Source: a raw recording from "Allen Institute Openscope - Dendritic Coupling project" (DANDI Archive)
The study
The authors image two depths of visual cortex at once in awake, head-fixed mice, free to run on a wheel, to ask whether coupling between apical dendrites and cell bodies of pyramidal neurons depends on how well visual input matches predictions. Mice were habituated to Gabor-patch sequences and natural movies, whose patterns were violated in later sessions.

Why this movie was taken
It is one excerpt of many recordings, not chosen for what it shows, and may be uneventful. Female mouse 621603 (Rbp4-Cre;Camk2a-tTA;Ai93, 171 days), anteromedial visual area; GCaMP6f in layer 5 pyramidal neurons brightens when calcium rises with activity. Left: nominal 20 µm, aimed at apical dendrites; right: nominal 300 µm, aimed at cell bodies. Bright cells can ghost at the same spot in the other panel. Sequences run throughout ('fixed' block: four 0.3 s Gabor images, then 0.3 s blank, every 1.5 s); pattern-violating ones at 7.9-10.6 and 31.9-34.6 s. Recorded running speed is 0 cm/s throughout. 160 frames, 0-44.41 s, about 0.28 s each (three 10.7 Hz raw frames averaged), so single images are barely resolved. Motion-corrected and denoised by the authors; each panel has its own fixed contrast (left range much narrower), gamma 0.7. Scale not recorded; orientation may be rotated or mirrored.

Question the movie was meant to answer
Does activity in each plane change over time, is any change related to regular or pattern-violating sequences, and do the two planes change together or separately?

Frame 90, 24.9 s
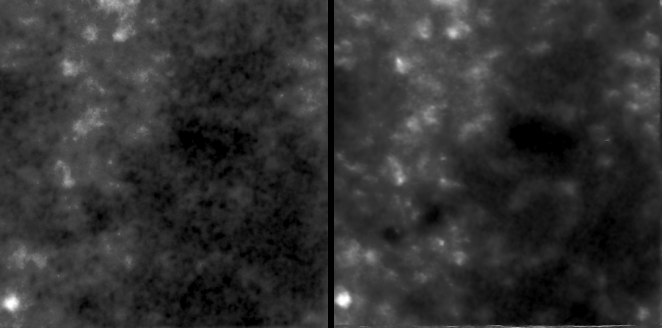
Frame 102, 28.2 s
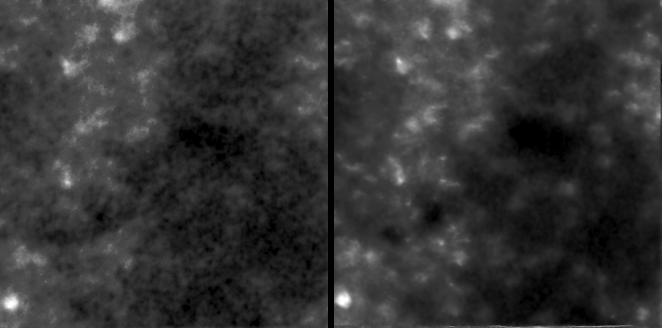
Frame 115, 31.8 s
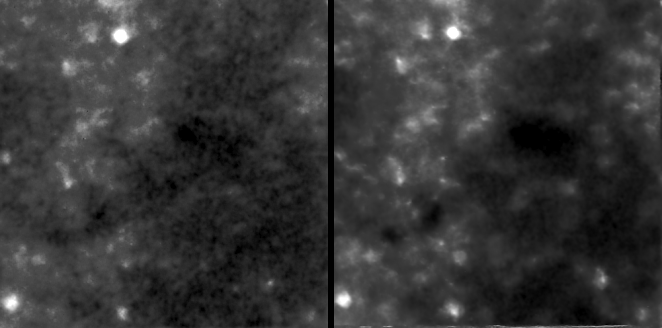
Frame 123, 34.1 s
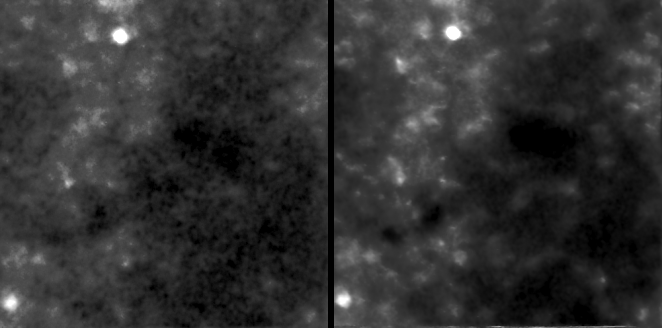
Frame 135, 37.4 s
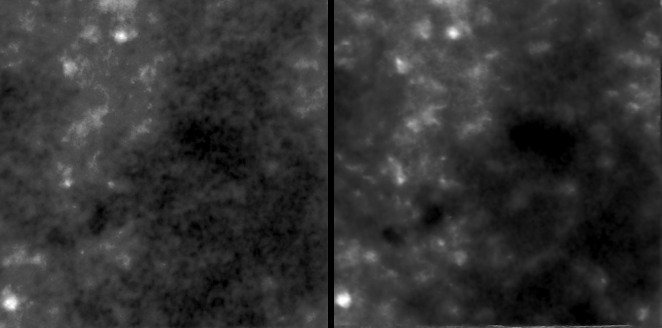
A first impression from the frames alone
Superficial spot brightens about two seconds before the deep cell bursts. Seen: the superficial spot begins rising near 28.5 s, is slightly raised at 29.0 s and conspicuous at 30.4 s. The deep cell at the same place is still modest at 30.4 s and peaks only at 31.0 s. A simple ghost at a fixed fraction should rise with its source. Known: nominally deep and tuft compartments of one layer 5 cell can be active in either order, but a tuft lead of two seconds would be very long for a dendritic spike driving its soma. Inference: the likeliest cause is a denoiser that uses neighbouring frames and smears a strong event backward in the dim plane. The wedge-shaped cell supports this, because its superficial copy also crept up from about 4 s, again roughly two seconds before its 6.1 s rise. A similar lead in two unrelated cells suggests a fixed temporal window. Either this is an artefact that could create false dendrite-first timing across the dataset, or it is slow superficial calcium before a burst.

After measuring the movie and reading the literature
Early superficial glow is a likely denoising artefact
A faint spot that seems to light up about two seconds before a deep neuron fires is most likely that neuron's own ghost image smeared backward in time by the denoising software, because a step at the same fixed lead (about 30 raw camera frames before the peak) appears in the superficial panel of all six movies examined.

The decisive test could not be run: raw, undenoised frames were not available. What follows rests on denoised movies, and the name of the denoiser is inferred.

A layer 5 neuron in the deep panel bursts near 31.0 and 33.1 s. The matching superficial spot begins to glow at 28.2 s, holds a plateau, then brightens again near 30.1 s, before the deep cell rises at 30.44 s. The observation is real, for this one cell. Read literally, a dendrite led its soma by over two seconds.

The biology does not need that. In this clip the superficial panel is largely a copy of the deep one (r = 0.975 after a small offset; 0.09-0.51 in five other movies). The next-day session of the same mouse shows thin processes in its superficial panel instead. The spot is therefore most simply the deep cell's ghost. Yet an instantaneous ghost cannot rise while its source dips, as it does over frames 102-109. Future frames seem to have been mixed into present ones.

Event averages support this. In the superficial plane of six of six movies, signals are flat until about nine displayed frames before the jump (ten before the peak, or 30 raw frames), then step to a plateau. The step is upward at 163 of 180 distinct superficial sites and 123 of 162 deep ones. Random-time controls lack it. It stays at the same frame count at 10.7 and 9.5 Hz, a modest test. In the main movie, 9 of 11 sites with a usable ghost are best fitted by adding future deep signal, with a median symmetric half-width of ten frames.

Against this: two of the 11 sites prefer past-only smoothing, and widths scatter from 7 to 16. Deep planes are mixed; in rec_15983876 only 8 of 24 deep sites step up, and 11 sit below baseline before the event. So the claim is for superficial planes, and for most deep panels but not all.

Our own preparation is not the cause. Averaging three raw frames can shift an onset by at most 0.28 s, the excerpt is continuous, and the early step is unsaturated.

The seen part is a fixed-lead precursor. The untested part is its cause; a denoiser reading about 30 frames either side, such as DeepInterpolation, is inferred. That temporal denoisers produce premature responses is already in print (PMC12749375). What is left is a local caution: in these denoised files a dim ghost can appear to lead its source by up to about 2.8-3.2 s, so dendrite-first timing needs undenoised, crosstalk-corrected traces. As biology, I score it an artefact.

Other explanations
1. Slow superficial or tuft calcium before the soma burst: about 0.03. Against: in this clip the left image is r = 0.975 with the deep image and the spot is at the ghost offset; the same edge occurs at unrelated sites in 4 mice and two frame rates, and in most deep panels. A small real signal underneath is untested without raw frames.
2. Simple instantaneous ghost alone: about 0.01. It cannot rise while its source falls (frames 102-109).
3. Movement: about 0.01. The surrounding annulus changes by 1 unit or less while the spot rises about 20; recorded running is 0.
4. Display or excerpt processing: about 0.02. Averaging three raw frames can move an onset by at most about 0.28 s, not 2.2-2.5 s; the excerpt is continuous; shrinking is spatial; contrast and gamma act on each pixel alone, and the early step is unsaturated after linearising.
5. Event-selection bias: random-time nulls at the same pixels lack the plateau, and selection used only three adjacent frames at the jump.
6. Another temporal denoiser with similar reach: included in the 0.93, not separated from DeepInterpolation.

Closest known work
PMC12749375 (opened), nearest: temporally dependent denoisers intertwine information across time, give 'premature or delayed responses' near a stimulus, and alter Granger causality. Same kind of artefact. Differs: Drosophila 2pSAM data, DeepCAD-RT and SRDTrans. Left as new: only the local case, a fixed edge about 10 display frames before the peak in this dataset, turning a ghost into a false superficial lead.
PMC10555843 (opened): DeepInterpolation and DeepCAD-RT predict a frame from past and future frames and are biased when dynamics are fast for the frame rate. No two-plane timing in passages read.
PMC10766531 (opened): DeepInterpolation loses high-frequency signal; mentions a public model pre-trained on Ai93 two-photon data.
PMC13537764 (opened): tuft/soma study using a modified DeepInterpolation with windows before and after each frame; no such artefact in passages read.
PMC6974354 (opened; abstract): tuft signals highly coupled to soma in layer 5; no multi-second tuft lead in passages read.
PMC12552699 (opened): adjacency-based denoisers need high-resolution imaging to prevent over-smoothing.
PMC8833814 (DeepInterpolation): not openable. Its 30+30 setting is from memory, a lead only.

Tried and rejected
Past-only smoothing: best in 2 of 11 sites; in a check it also edged ahead in 2 of 6 cells (c113, c26), and cell c35 fitted symmetric width 17. Free-lag kernel: too noisy. Constant ghost ratio: peak ratios spread 0.003-0.12 through clipping and weak spots. Pre-event dip as a general signature: rejected; 2-28% of deep events in five movies, 48% in rec_15983876. Post-event shoulder as proof: weak, because ordinary decay also gives a drop (163 of 180 left sites), and the bootstrapped post-event edge is scattered in several panels. Left panel as pure ghost: the residual after removing the deep image still correlates r = 0.35 between halves, from misregistration or weak real structure. Only 11 of 21 main-movie sites had a ghost clear enough to fit.

